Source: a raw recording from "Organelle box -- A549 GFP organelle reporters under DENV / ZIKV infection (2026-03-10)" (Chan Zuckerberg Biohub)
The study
Live A549 human lung adenocarcinoma cells, each well carrying one GFP-tagged organelle marker (NPM1, H2BC21, ACTB, SLC3A2 or G3BP1), were imaged in 3D every 6 h on a spinning-disk confocal in two uninfected wells, a Dengue-virus well and a Zika-virus well. The collection allows organelle and cell appearance to be compared across conditions.

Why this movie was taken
It is one field of uninfected control well B1, one of 32 uninfected fields with this marker (wells A1, B1), not chosen for what it shows. Left: GFP-tagged NPM1, a nucleolus marker, as a maximum projection that may not span the cells' whole depth; gamma 0.7, fixed contrast, brightest parts can saturate. Right: label-free phase, one plane, reconstructed from brightfield. Scale 0.353 µm per pixel. Only 4 frames, at 0, 6, 12 and 18 h after the first; no virus was added to this well. Cells can move, divide or detach unseen between frames. Bleaching, drift and focus are uncorrected. Fields of one well may overlap and are not independent replicates.

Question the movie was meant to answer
In uninfected cells, what do the NPM1 signal and the cells' number, shape and position look like, and do they change over 18 h, as a baseline for infected wells?

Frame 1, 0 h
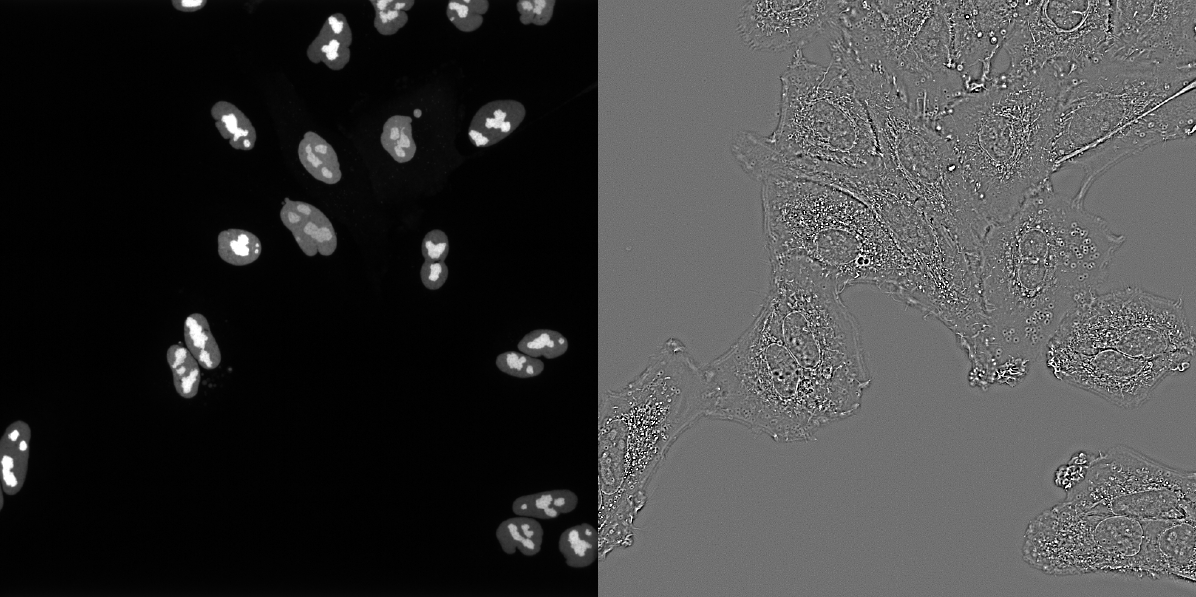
These A549 cells carry GFP on NPM1, a protein that concentrates in the outer, granular part of the nucleolus, where ribosomal subunits are assembled. From other work, NPM1 pentamers condense there with rRNA and ribosomal proteins (PMC4786410), while a mobile pool exchanges with the nucleoplasm; nucleolar stress or mitosis can shift that balance. This uninfected well sets how much nucleolar form, cell number and cell shape vary without virus.

The cells are in interphase: all of the roughly 20 nuclei hold distinct nucleoli, often large and lobed as if several had fused, over a weaker nucleoplasmic pool, and no rounded mitotic cell is evident. Phase shows spread, granular cells joined in patches, with open substrate to move into.

The population is already uneven. Three neighbouring nuclei keep more NPM1 outside the nucleolus: their nucleoli are only 2 to 3 times brighter than the nucleoplasm, against at least 4 times in most others, although their summed signal is ordinary. They therefore differ in NPM1 partitioning rather than simply expressing less. Two of them, adjacent, also carry NPM1 through the cytoplasm. In other uninfected fields such haze often marks adjacent pairs with small nuclei, so these are probably sisters still re-importing NPM1 after a recent division. One has a small NPM1-positive body, about 3 µm across, beside it, probably a micronucleus. Several nuclei sit in close pairs, some apparently within one cell outline, and one pair forms a dumbbell, suggesting binucleation, recent division or a constricted nucleus.

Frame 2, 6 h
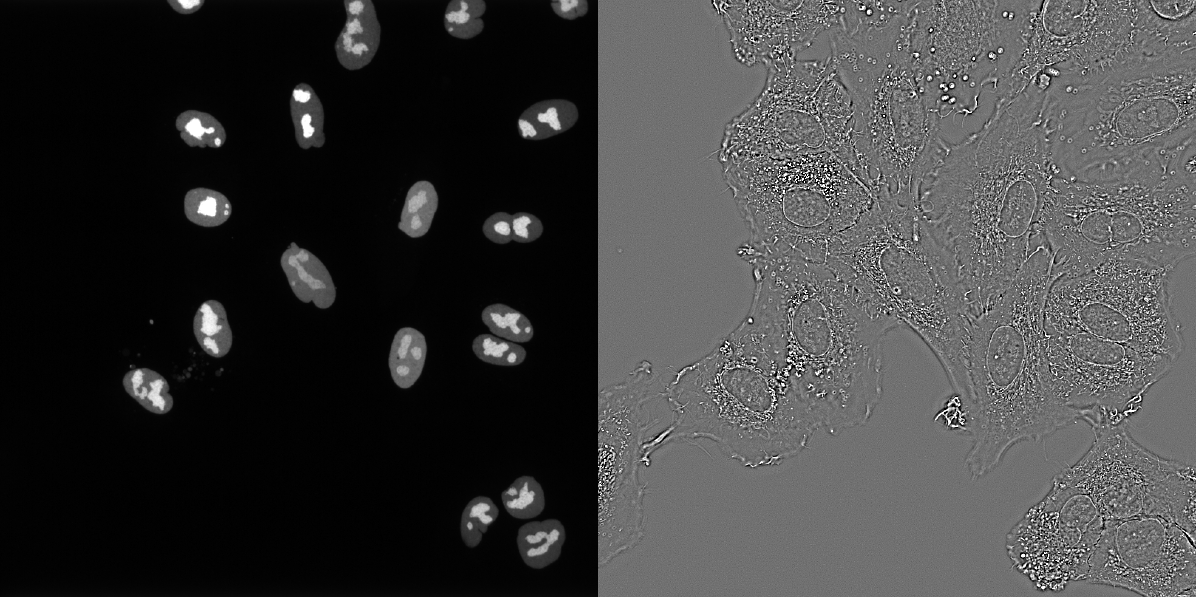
The cells spent this interval migrating and rearranging rather than multiplying: similar nuclei remain, no rounded mitotic cell is evident, and the left-edge nuclei have left the field, though cytoplasm is still visible there. The right-hand cells have met the lower group, closing part of the gap.

This motion sorts the close pairs. The lower-left nuclei have moved from about 13 to 31 µm apart, centre to centre, each apparently in its own cell, so that pair was two neighbours, possibly sisters, not a binucleate cell. The right-hand pair still shares one outline, so it could be binucleate or two closely joined sisters. The dumbbell persists after turning, which argues against a division in progress.

Nucleoli keep individual signatures for hours: one nucleus retains its single large nucleolus with two small satellites. The notched dim nucleus has gone from separate bodies to one long, connected nucleolus, probably by coalescence, which in other human cells takes hours to complete (PMC6879204).

Three dim nuclei persist with the same low nucleolus-to-nucleoplasm ratio, favouring a stable cell difference over transient stress. The cytoplasmic NPM1 seen in two of these cells at the start has almost gone, as expected if they were finishing nuclear import after division. One dim nucleus must have travelled over 75 µm if these are the same three cells. The presumed micronucleus is no longer visible; its fate is unknown.

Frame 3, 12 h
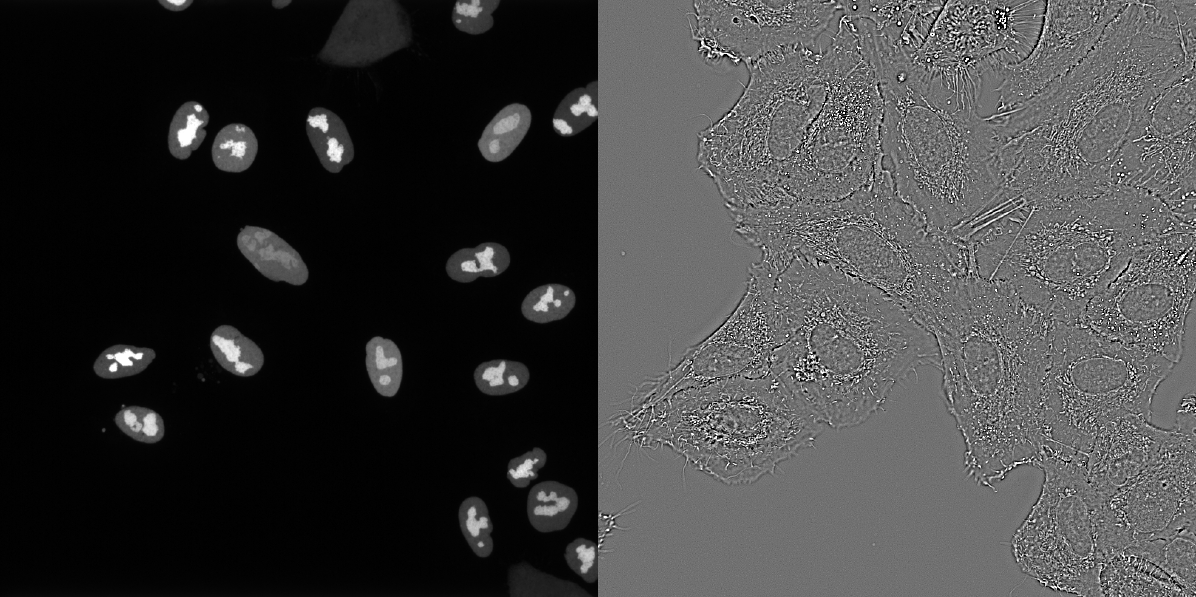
Two cells now appear to be in mitosis, the first caught in the act here. At the upper edge, NPM1 fills a whole cell with no nucleus or nucleolus visible, and phase shows a dense body anchored by radial retraction fibres; a similar diffuse cell lies at the lower edge. From other work, mitotic kinases and the halt in rRNA synthesis dismantle nucleoli, releasing NPM1 into the cell. Both cells are cropped and no chromosomes are visible, so the stage is unknown.

The right-hand pair has separated from 11 to 31 µm into distinct cells, so it was two joined cells, probably sisters, not one binucleate cell. The dumbbell's nucleolus now appears to cross its waist, and that waist has widened from about 6 µm at the start to over 9 µm, favouring one constricted nucleus that is relaxing as it spreads.

Nucleoli keep remodelling: in the lower dim nucleus two of three bodies have joined into an L. The notched nucleus has enlarged by about a sixth, to the largest in the field, and its nucleolus has become fainter and ragged, possibly through early mitotic dispersal or stress. The other two dim nuclei keep their low nucleolar contrast but lack that ragged fading. Cells keep migrating, and one has probably entered from the left.

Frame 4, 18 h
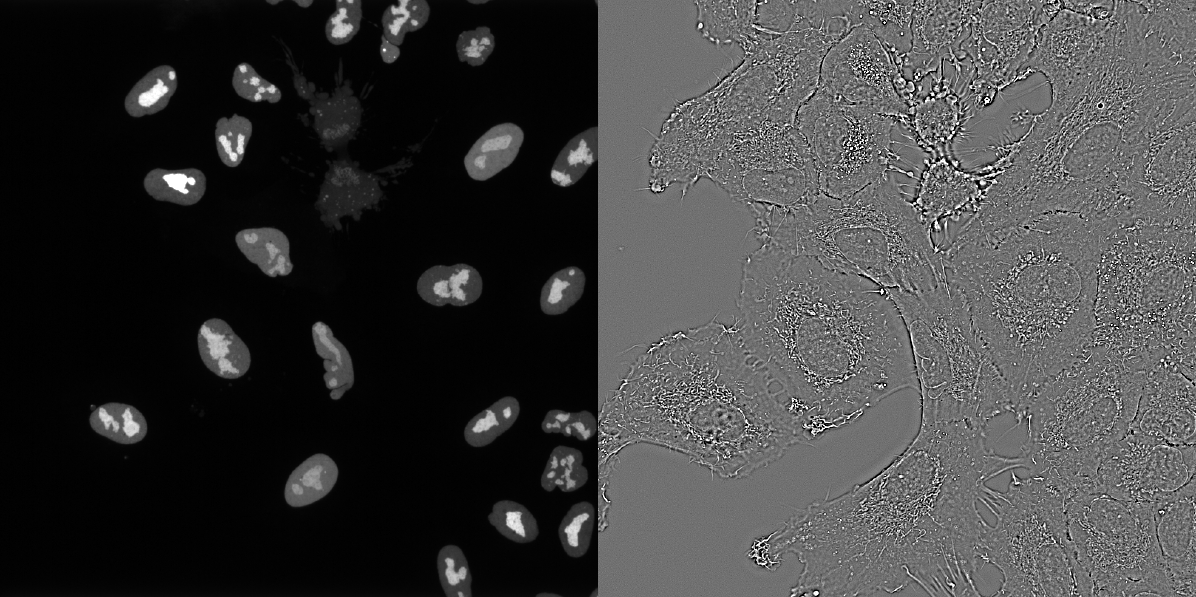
One cell is now splitting in two, the clearest evidence that this uninfected population is cycling. Its blebbing halves are joined by a narrow bridge, anchored by retraction fibres. Each has a weak, mottled NPM1 patch facing its sister and scattered small foci, but no nucleolus. This fits telophase or cytokinesis: from other work, NPM1 joins the layer coating mitotic chromosomes (PMC4032110) and gathers in nucleolus-derived foci before rejoining new nucleoli. Its mother was probably the interphase cell that stood here 6 h ago, whose nucleus is missing, rather than the upper mitotic cell: mitosis averages about 45 min across seven human and mouse lines (PMC5077699).

Other divisions probably finished unseen: fully formed nuclei have risen slightly to about 22. Two normal nuclei lie where the upper mitotic cell was. A pair at lower right, with weak summed signal, and another at upper left, where one large nucleus is no longer recognisable, carry several small nucleoli, as early G1 daughters often do.

The nucleus in the notched nucleus's place has distinct nucleoli but is about a fifth smaller, and NPM1 now faintly fills its cytoplasm. Its signal is not halved, so recent division is uncertain; leakage from a damaged nucleus is an alternative. Below it, two dim nuclei replace one, through migration or division; one is narrow and folded in a stretched cell, while the other's cell spreads into the gap.

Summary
NPM1 concentrates in the granular nucleolus, where ribosomal subunits are assembled, and leaves a weaker nucleoplasmic pool. From other work, it exchanges between the two and spreads through the cell when nucleoli dismantle at mitosis.

At 0 h about 20 interphase nuclei hold distinct, often lobed nucleoli; three neighbouring nuclei have low nucleolar contrast, and two of them lie in cells with cytoplasmic NPM1, probably sisters that recently divided. By 6 h that haze has almost gone and the cells have mainly migrated: one close pair has parted and the gap between groups has narrowed. Nucleoli keep recognisable forms while some change, probably by coalescence, as in the notched dim nucleus.

At 12 h two cropped cells carry diffuse NPM1 without nucleoli, and phase supports mitosis, most clearly for the upper one. At 18 h another view of the cycle appears: a cell in telophase or cytokinesis, its blebbing halves holding weak NPM1 patches and small foci. Paired nuclei with several nucleoli, at lower right and upper left, suggest earlier divisions completed unseen. Spreading and probable proliferation have joined most cells into a sheet.

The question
The movie answers partly. All four frames show that uninfected interphase cells keep nucleolar NPM1 over a nucleoplasmic pool, with large differences between cells and no general loss of nucleoli. Median nuclear area rises from about 175 to 210 µm² while summed projected NPM1 per nucleus stays level; nucleolar peaks dim modestly, by up to a third in some nuclei. Flattening could explain this, though focus or bleaching may contribute, and other uninfected fields show no consistent fall. Nucleolar outlines change within 6 h. NPM1 fills the whole cell only in mitosis (12 and 18 h), and a weak cytoplasmic haze appears at 0 h and around one nucleus at 18 h; infected-well analyses should separate out both. Visible interphase nuclei number about 20, 19, 19 and 22 at 0, 6, 12 and 18 h, of which about 14, 15, 15 and 18 are uncut by the border, plus dividing cells, but migration confounds growth. Cells stay mostly spread, with mitotic rounding, stretching and rearrangement. Saturation, projection and 6 h gaps prevent firm statements about intensity or lineage, and one field cannot define the baseline.

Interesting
1. Low nucleolar contrast may be a heritable cell state. Three such nuclei persist through 12 h and four are present at 18 h, two where one had been. Their nucleoli stay only about 2 to 2.6 times brighter than the nucleoplasm, yet their summed signal is ordinary, so altered partitioning is likelier than low tagged-NPM1 expression. Two were probably sisters, and their contrast stayed low long after the haze cleared. Confidence is moderate for persistence, low for inheritance. Track lineages every 10 min, then bleach NPM1 to measure exchange and measure rRNA synthesis.

2. A nuclear constriction may relax. The dumbbell has a nucleolus in each lobe at 0 and 6 h and one apparently across the waist at 12 h. Its waist widens from about 6 to 8, 9 and 12 µm while its length stays near 22 µm, though both notches remain at 18 h. This favours one deformable nucleus, but overlapping nuclei remain possible. Confidence is low to moderate; test with lamin and DNA labels in frequent 3D imaging.

3. Stretching may deform nuclei and nucleoli together. At 18 h a dim nucleus is narrow and folded in a stretched cell beside the open gap. The association is visible but its cause is a guess, and recent division could contribute. Test with micropatterns or myosin inhibition, with lamin imaging.

